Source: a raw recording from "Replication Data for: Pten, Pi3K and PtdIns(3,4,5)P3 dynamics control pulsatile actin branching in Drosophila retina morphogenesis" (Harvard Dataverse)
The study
Confocal imaging of the living Drosophila retina (pupal, inferred; exact age not recorded). Wild-type eyes are compared with eyes altered in Pten, Pi3K or Rac, using reporters of junctions, F-actin, myosin II, Abi, PIP3, Rac1, Pi3K and Pten. Pi3K makes the membrane lipid PIP3 and Pten removes it.

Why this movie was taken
It is one of several Rac1 recordings of pten3 mutant eyes (EGUF method), with wild-type recordings for comparison. Grey is GFP-tagged Rac1; it shows where the protein is, not whether it is active. Ommatidia are seen face-on; each normally has four cone cells inside two primary pigment cells, surrounded by lattice cells and bristles. Single panel, 60 frames about 60 s apart, 0 to 59 min; 0.106 µm per pixel is stated, but the frames were downscaled, so the scale in this copy is unsure. No stimulus is recorded. Stacks were z-aligned, Gaussian-smoothed and projected, so depth is lost. The eye is curved and the slab thin: dark edges, changes in visible area and overall fading can be focus drift or bleaching, and sudden whole-field jumps are probably movement.

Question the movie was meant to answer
In a pten3 mutant eye, where is Rac1 among the cells and their contacts, and does its level or distribution change over about an hour?

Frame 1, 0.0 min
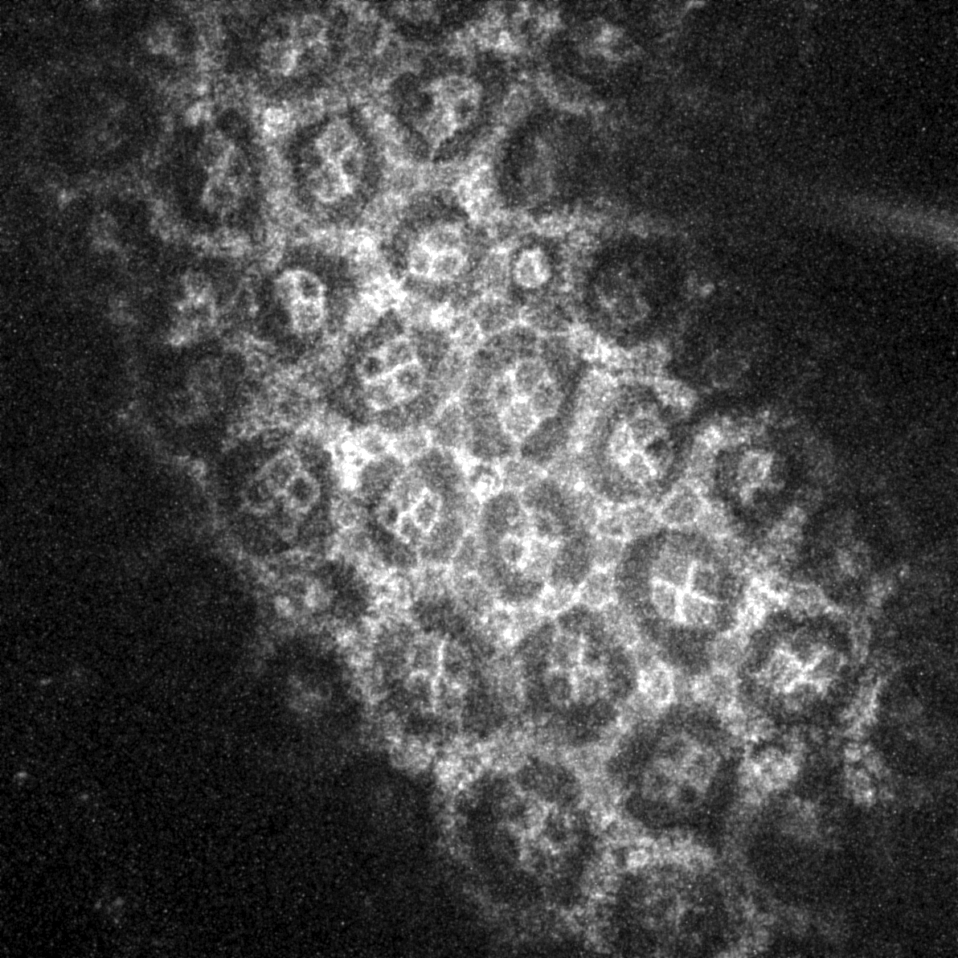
The pupal retina is an epithelium of repeating ommatidia, each with four cone cells enclosed by two primary pigment cells and set in a lattice of secondary and tertiary pigment cells and bristles. Its shape depends on adhesion and on actomyosin that tightens contacts, balanced by branched actin that pushes them outward. Rac1, when GTP-bound, drives that branched actin through the Abi-containing WAVE complex. In many cells PIP3 helps recruit Rac activators, so losing Pten, which removes PIP3, could shift where Rac1 gathers or how its level varies over time. The recording tests this without any added stimulus.

At the start, Rac1 is unevenly shared among cell types. It is concentrated where cone cells meet one another, drawing a sharp cross in several ommatidia, and is also high in the lattice cells, as outlines and diffuse patches. The primary pigment cells between them hold much less, forming dim collars. Cone groups differ in shape and in visible cell number, and the lattice looks broad and irregular in places; the mutation may contribute, but so may the tilt of the curved eye through the thin slab. Rac1's activity cannot be read from this, and whether these levels differ from normal needs the wild-type recordings.

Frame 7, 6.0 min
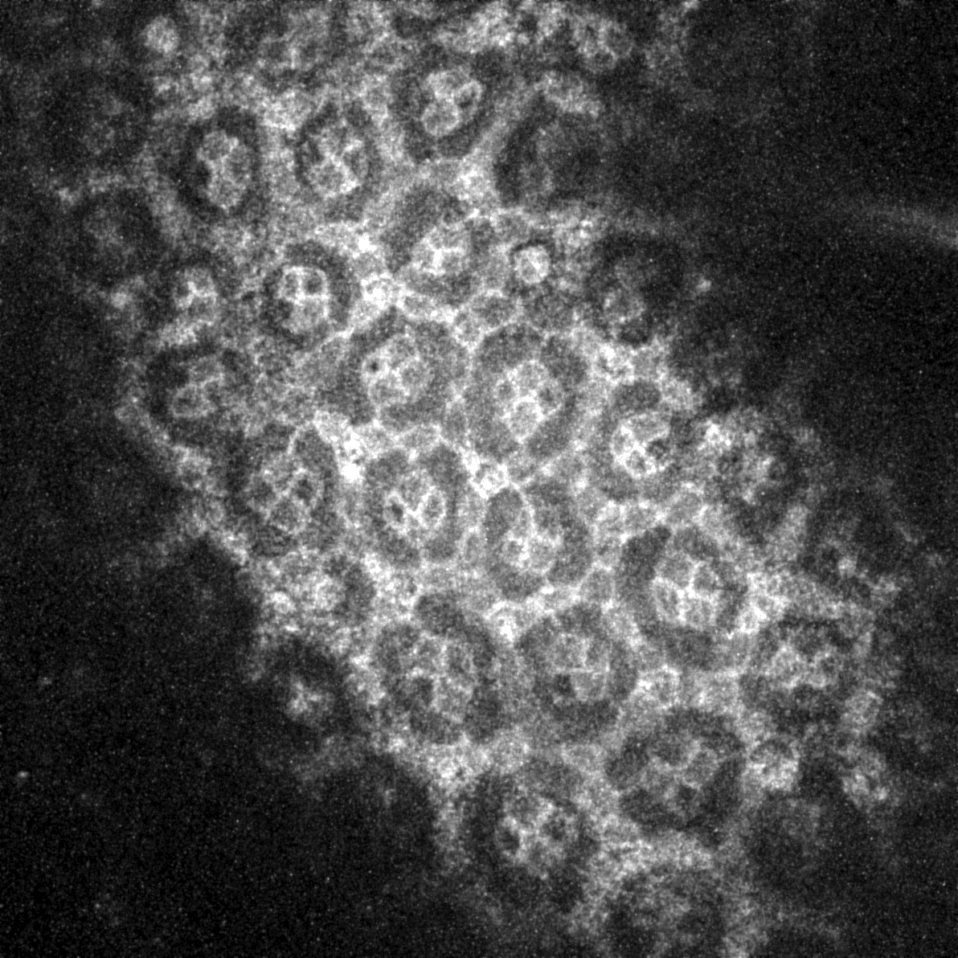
Rac1's division among cell types holds over these six minutes: cone cells and lattice cells stay rich in it, primary pigment cells stay poorer, and the strongest patches at lattice corners and around bristle groups largely persist. In an unstimulated epithelium, individual Rac1 molecules probably exchange between membrane and cytoplasm all the time while this overall pattern is maintained.

Within the cone groups the pattern is less steady. Several crosses of cone-cell contacts that were sharp at the start have softened, with Rac1 now outlining rounder cone-cell profiles. Rac1 could be leaving those contacts, but ommatidia along one flank came into clearer view over the same minutes, so a small change in the depth sampled is the simpler explanation. It also qualifies my first note: one cone group that looked incomplete now shows four cells, so at least some of the variation in visible cell number was depth, not missing cells. No sustained tissue-wide rise or loss of Rac1 is evident yet.

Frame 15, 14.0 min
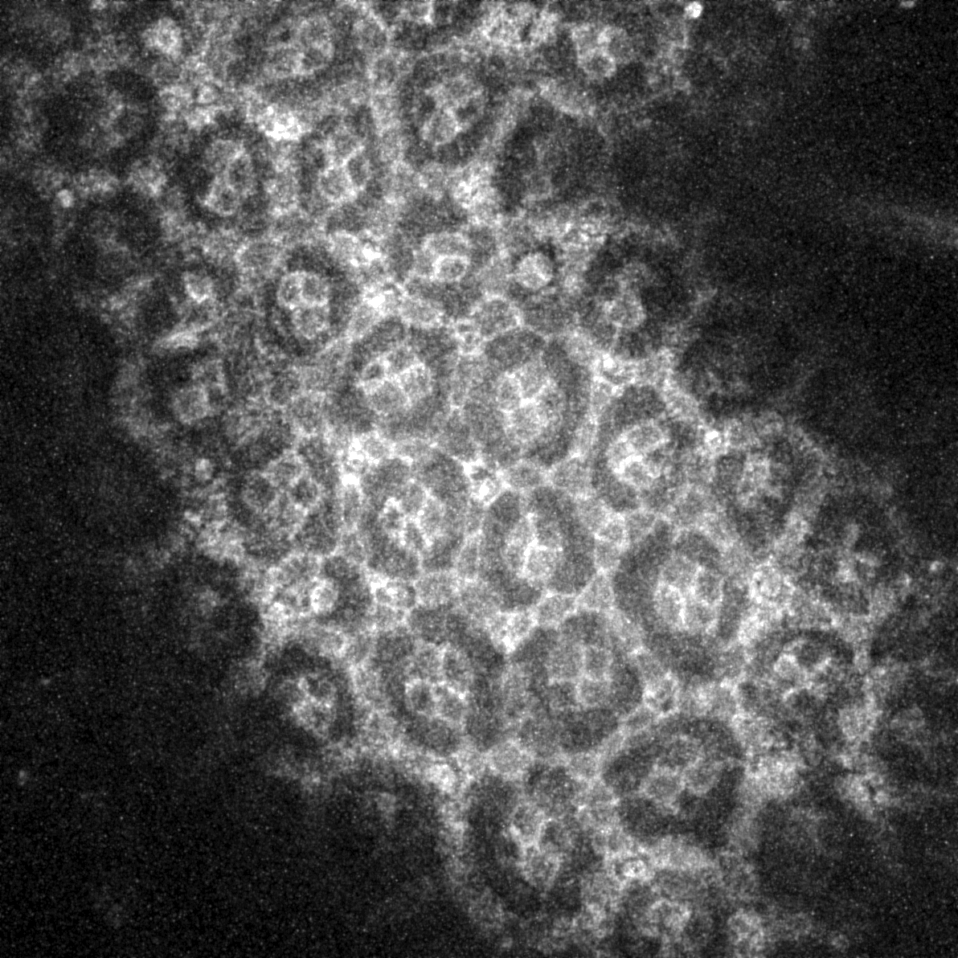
Rac1 remains at cone-cell contacts, but the softening I described at 6 min has mostly not reversed. The cone group beside the central ommatidium lost about a quarter of its contact contrast in the first six minutes and is still soft at 14 min, as are several neighbours. The ommatidium just below the central one goes the other way, its cross standing out most from about 9 to 13 min. Other contacts look sharper or blurrier from minute to minute, but these differences rarely carry into the next minute, so they are weak evidence for Rac1 exchange. More ommatidia have emerged along both flanks, so a shift in sampled depth probably explains much of the slower softening.

The small Rac1-poor spots tend to stay in the same cone cells in several ommatidia. That suits a large, stable organelle or a cell cut at a different depth better than vesicles passing through. Primary pigment cells stay Rac1-poor, and lattice corners and bristle groups stay rich. No coordinated pulse or sustained change in level is apparent, although brief local pulses at individual lattice contacts cannot be excluded.

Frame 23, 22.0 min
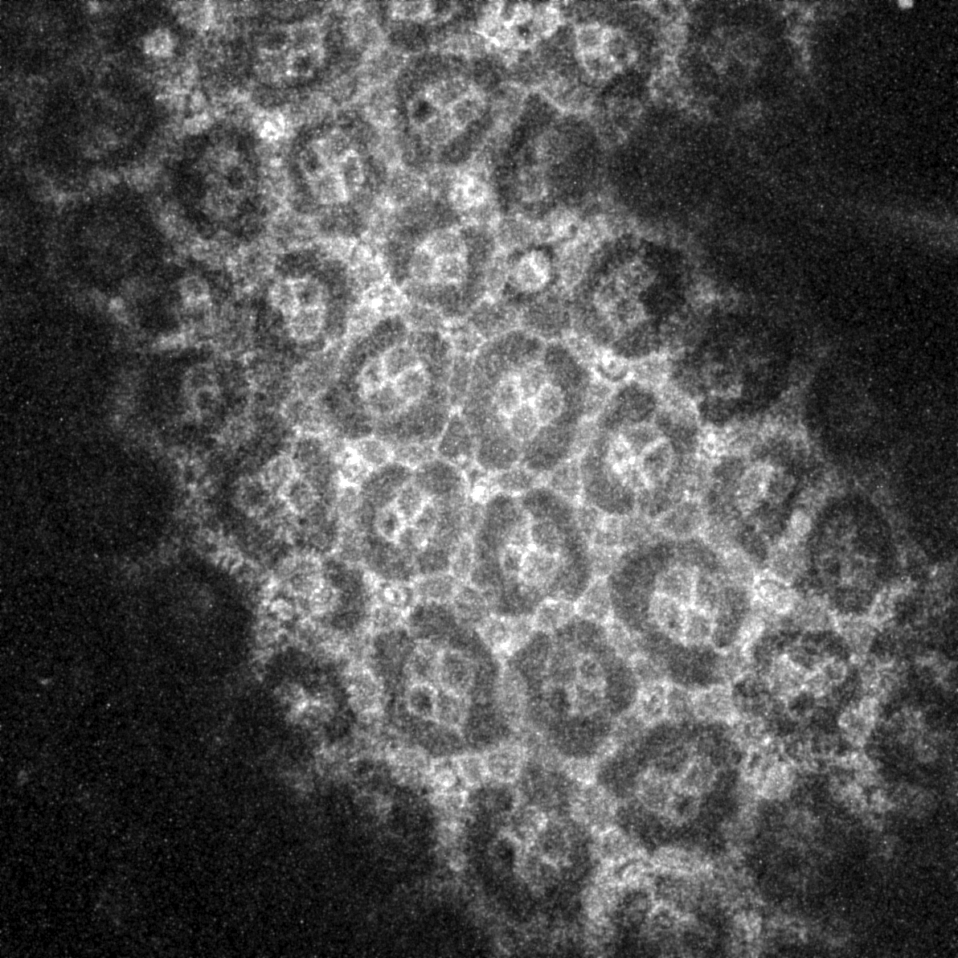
Rac1 keeps the same division among cell types, and its pattern at cone-cell contacts changes little between 14 and 22 min. The central cone group looks rounded at 14 min and sharply crossed at 17 and 22 min, while other groups fade or sharpen for a minute. Taken over several minutes, however, the same contacts are present in each central ommatidium and their average contrast is unchanged. The brief differences therefore give no support for opposite Rac1 pulses in neighbours.

One cone group that looked incomplete at 14 min resolves by about 19 min, but into three cells where its neighbours show four. A cone cell may really be missing there, or lie outside the slab. Beside it, a small Rac1-rich rounded profile in a dim collar stays compact throughout, so it may be a truly abnormal unit or a bristle group.

Lattice corners and bristle groups remain rich relative to their surroundings, though the centre has begun to dim by a few per cent. Cone groups on the left flank fade too, so focus drift or bleaching could account for both.

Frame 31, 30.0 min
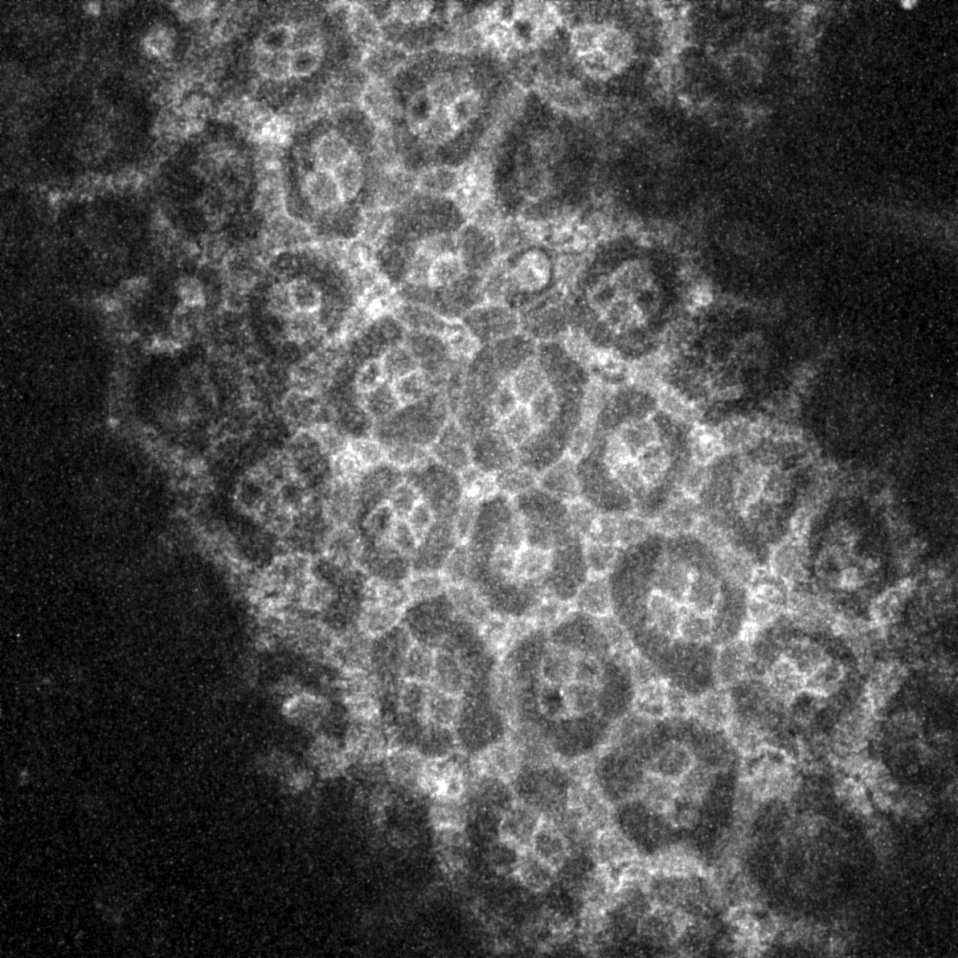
Rac1 now outlines borders somewhat more distinctly in the lattice between the central ommatidia and in some cone groups, without changing its division among cell types. Thin outlines separate lattice cells more clearly than at 22 min, and two central cone groups show sharper contacts against dimmer interiors, while at least one upper group becomes less sharp. Rac1 could be moving from cytoplasm to membrane in those cells, but a slab cutting closer to their junctions as the curved tissue shifts would look the same and is the simpler explanation.

The central cone group looks blurred around 23 to 25 min and broad at 30 min, with a cross at 27 min, yet its contacts persist when neighbouring minutes are taken together. Its upper-left neighbour changes more steadily, its branched contact sharpening from about 26 min. Only that slower kind of change is a reasonable candidate for a real local shift in Rac1, and depth could still produce it.

Some lattice corners gain on their surroundings while a bristle group loses slightly, so bleaching alone cannot explain the patch changes. The compact abnormal unit or bristle group persists.

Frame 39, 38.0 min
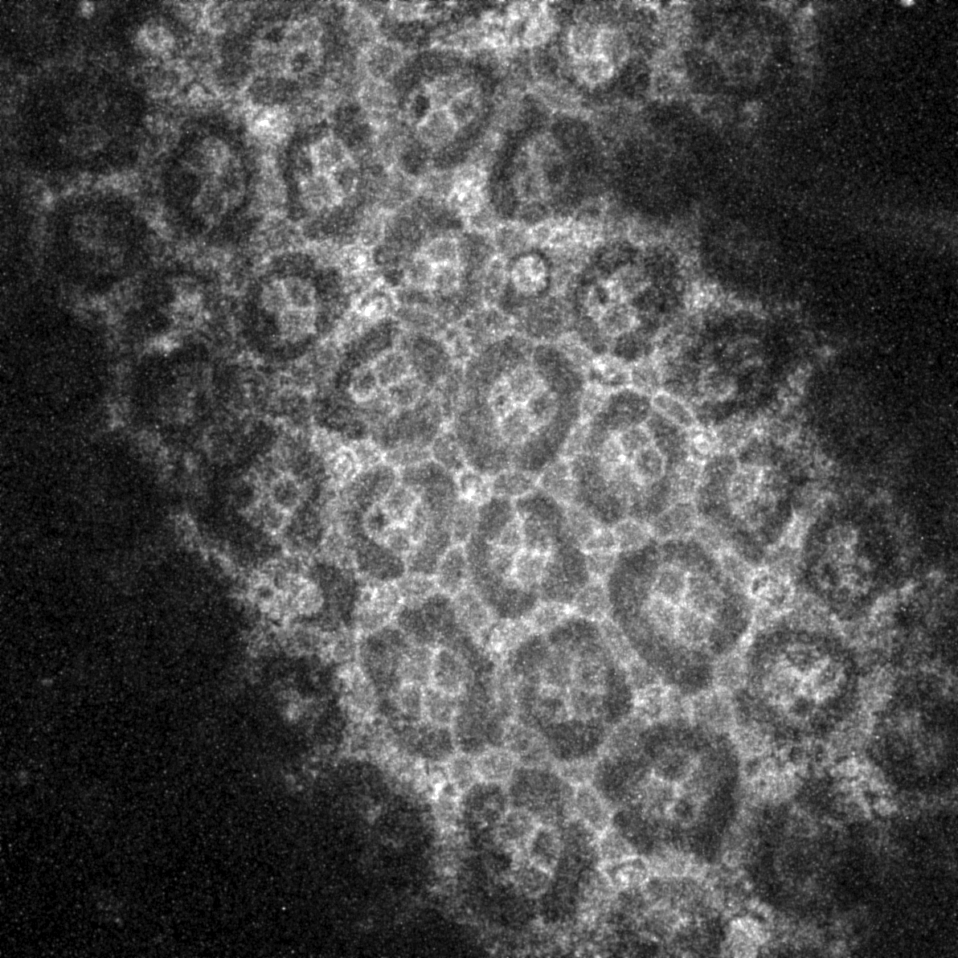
Rac1 keeps its division among cell types, and the borders that sharpened by 30 min stay about as distinct in the lattice, with only slight softening in some cone groups. Their persistence means I cannot say they were just a passing change in depth; a slab resting near the junctions and a modest lasting shift of Rac1 toward membranes both fit. The central ommatidium keeps its branched contact through about 37 min and shows rounder, dark-spotted cone profiles at 38 min, a single-minute change that says little about Rac1 leaving the contact.

Two upper cone groups, each dominated by a small ring at 30 min, show their full set of cells again within a minute or so: four in one, and three in the group beside the compact profile, which still shows no fourth. The compact Rac1-rich profile persists inside a narrow Rac1-poor ring. Bristle groups nearby have a similar nested layout, but its core is roughly twice as wide as theirs, so its identity stays open.

Bright patches at the lower-left margin weaken while other lattice corners stay rich, so local Rac1 loss is possible but focus drift would suffice. No shared Rac1 pulse appears.

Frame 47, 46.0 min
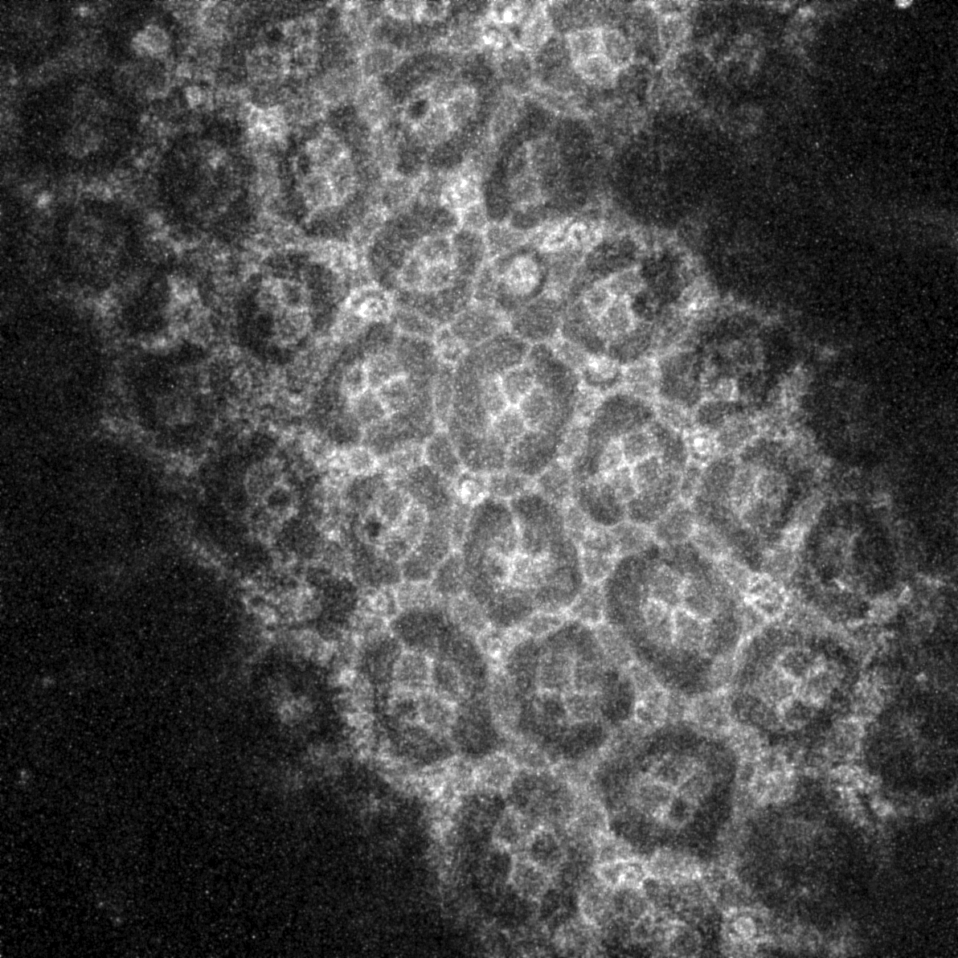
Rac1 still marks the contacts where cone cells meet in the upper central ommatidia, so the rounded, dark-spotted profiles at 38 min were momentary. The central group shows branches at 39 min, looks blurred at 42 min and has a clear cross at 46 min; its neighbour toward the left flank looks boldest at 42 to 43 min. These differences are no larger than the ordinary scatter between consecutive images, and the contact contrast averaged over several minutes has not risen, so they do not demonstrate Rac1 exchange or pulsing.

The central primary pigment cells look less distinct from their cone cells, because their own signal rises slightly. Lattice outlines also sharpen around the ommatidium just below. Together these favour a small change in sampled depth over a change in Rac1 abundance. Meanwhile, cone groups and a bright patch on the left flank fade, consistent with the curved tissue tilting out of focus there.

The compact Rac1-rich profile keeps its ring, which fits a large bristle group but does not exclude a small abnormal ommatidium. Rac1's overall division among cell types is unchanged.

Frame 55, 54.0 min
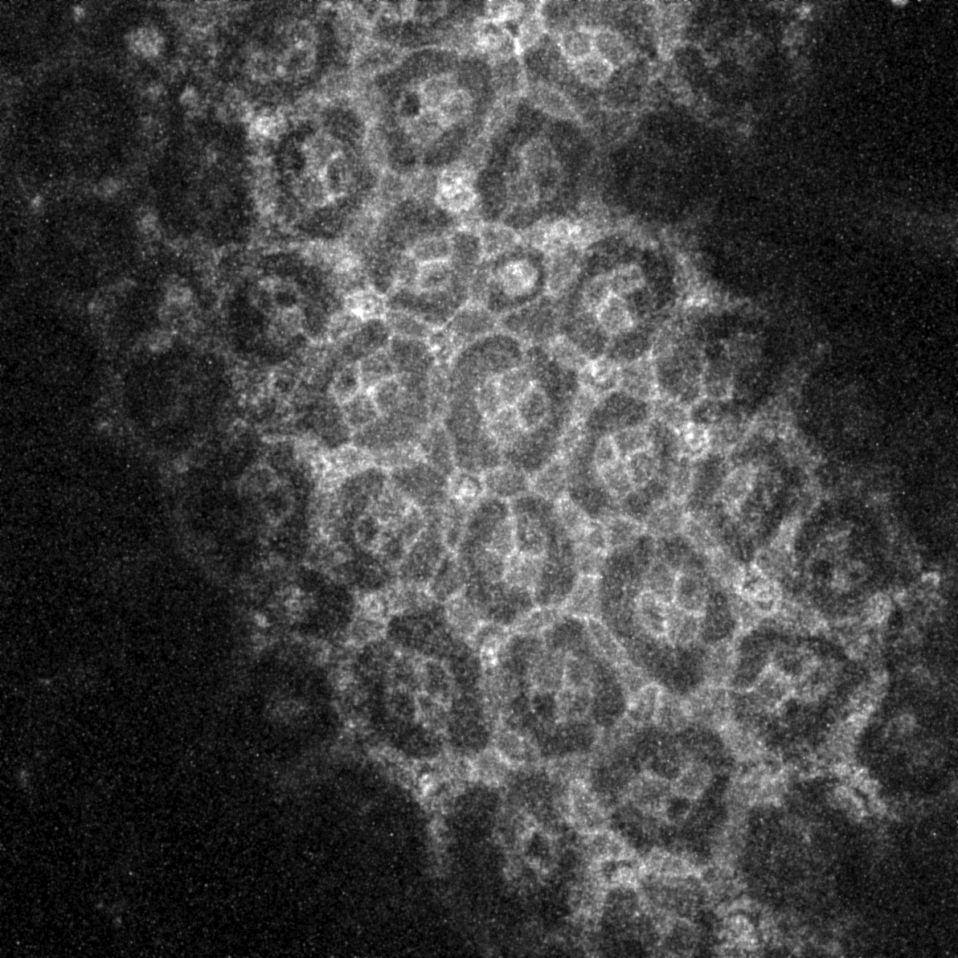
Rac1 keeps its division among cell types while its signal falls across the centre: cone cells, primary pigment cells and lattice cells around the central ommatidium all dim by nearly a tenth in eight minutes. Because all three fall together and their ratios change little, bleaching or drift is a better explanation than Rac1 leaving one compartment. The primary pigment cells stand out slightly more from the cone cells than at 46 min, suggesting a small depth shift back. The central cone group looks rounder at 54 min than at 49 min, but its contacts are no weaker than before.

In the ommatidium just below, one long straight border stays Rac1-rich throughout. Its inner part lies between two cone cells, and its outer part continues between the two primary pigment cells to the lattice. The left neighbour shows bright branches around Rac1-poor cells at 53 min that blur within a minute, too brief to distinguish a Rac1 pulse from slight movement or image noise.

Cone groups along the left flank and lower margin fade further, while lattice corners and bristle groups in the middle stay rich relative to their surroundings. The stronger loss at the edge fits tilt of the curved eye.

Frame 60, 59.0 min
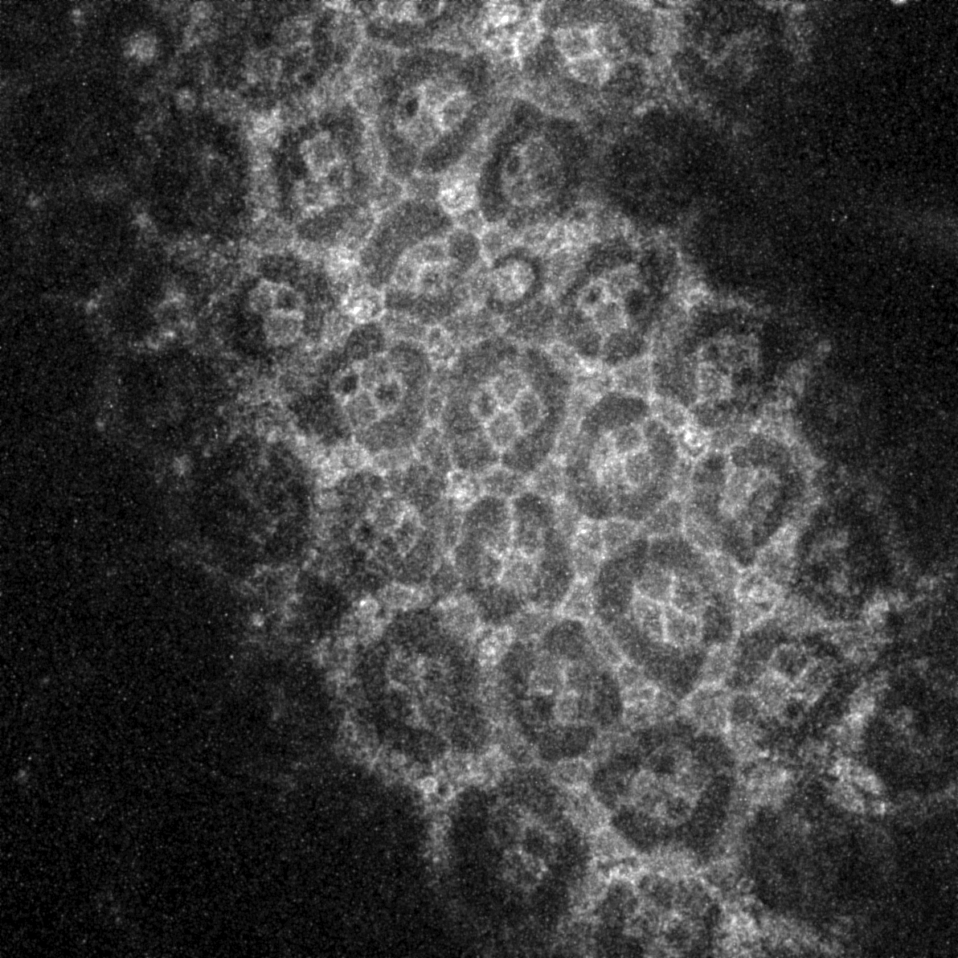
Rac1 ends the hour shared among cell types much as it began: high at cone-cell contacts and in lattice cells, low in primary pigment cells. The central cone group looks blurred at 55 min, has two Rac1-poor spots at 58 min and a clear cross at 59 min, but its contacts are present whenever these minutes are taken together. The spots lie in the two cone cells that showed them at the start, so they are recurring features of those cells. Its lower-right neighbour looks sharp at 56 to 57 min and softer afterwards, again within the usual scatter.

Two ommatidia below are steady: one keeps its long Rac1-rich border, partly between cone cells and partly between primary pigment cells, and the other a recognisable cross, so Rac1 enrichment can persist at particular contacts. A hazy group on the right flank resolves into several cone cells by 58 min, so depth limits what can be counted there.

Over the hour the centre loses about a quarter of its displayed signal, but cone cells, primary pigment cells and lattice cells fade nearly in step. No synchronised Rac1 pulse and no lasting move between cell types stands out. Whether Pten loss alters Rac1's level or local dynamics needs contact-by-contact measurement against wild type.

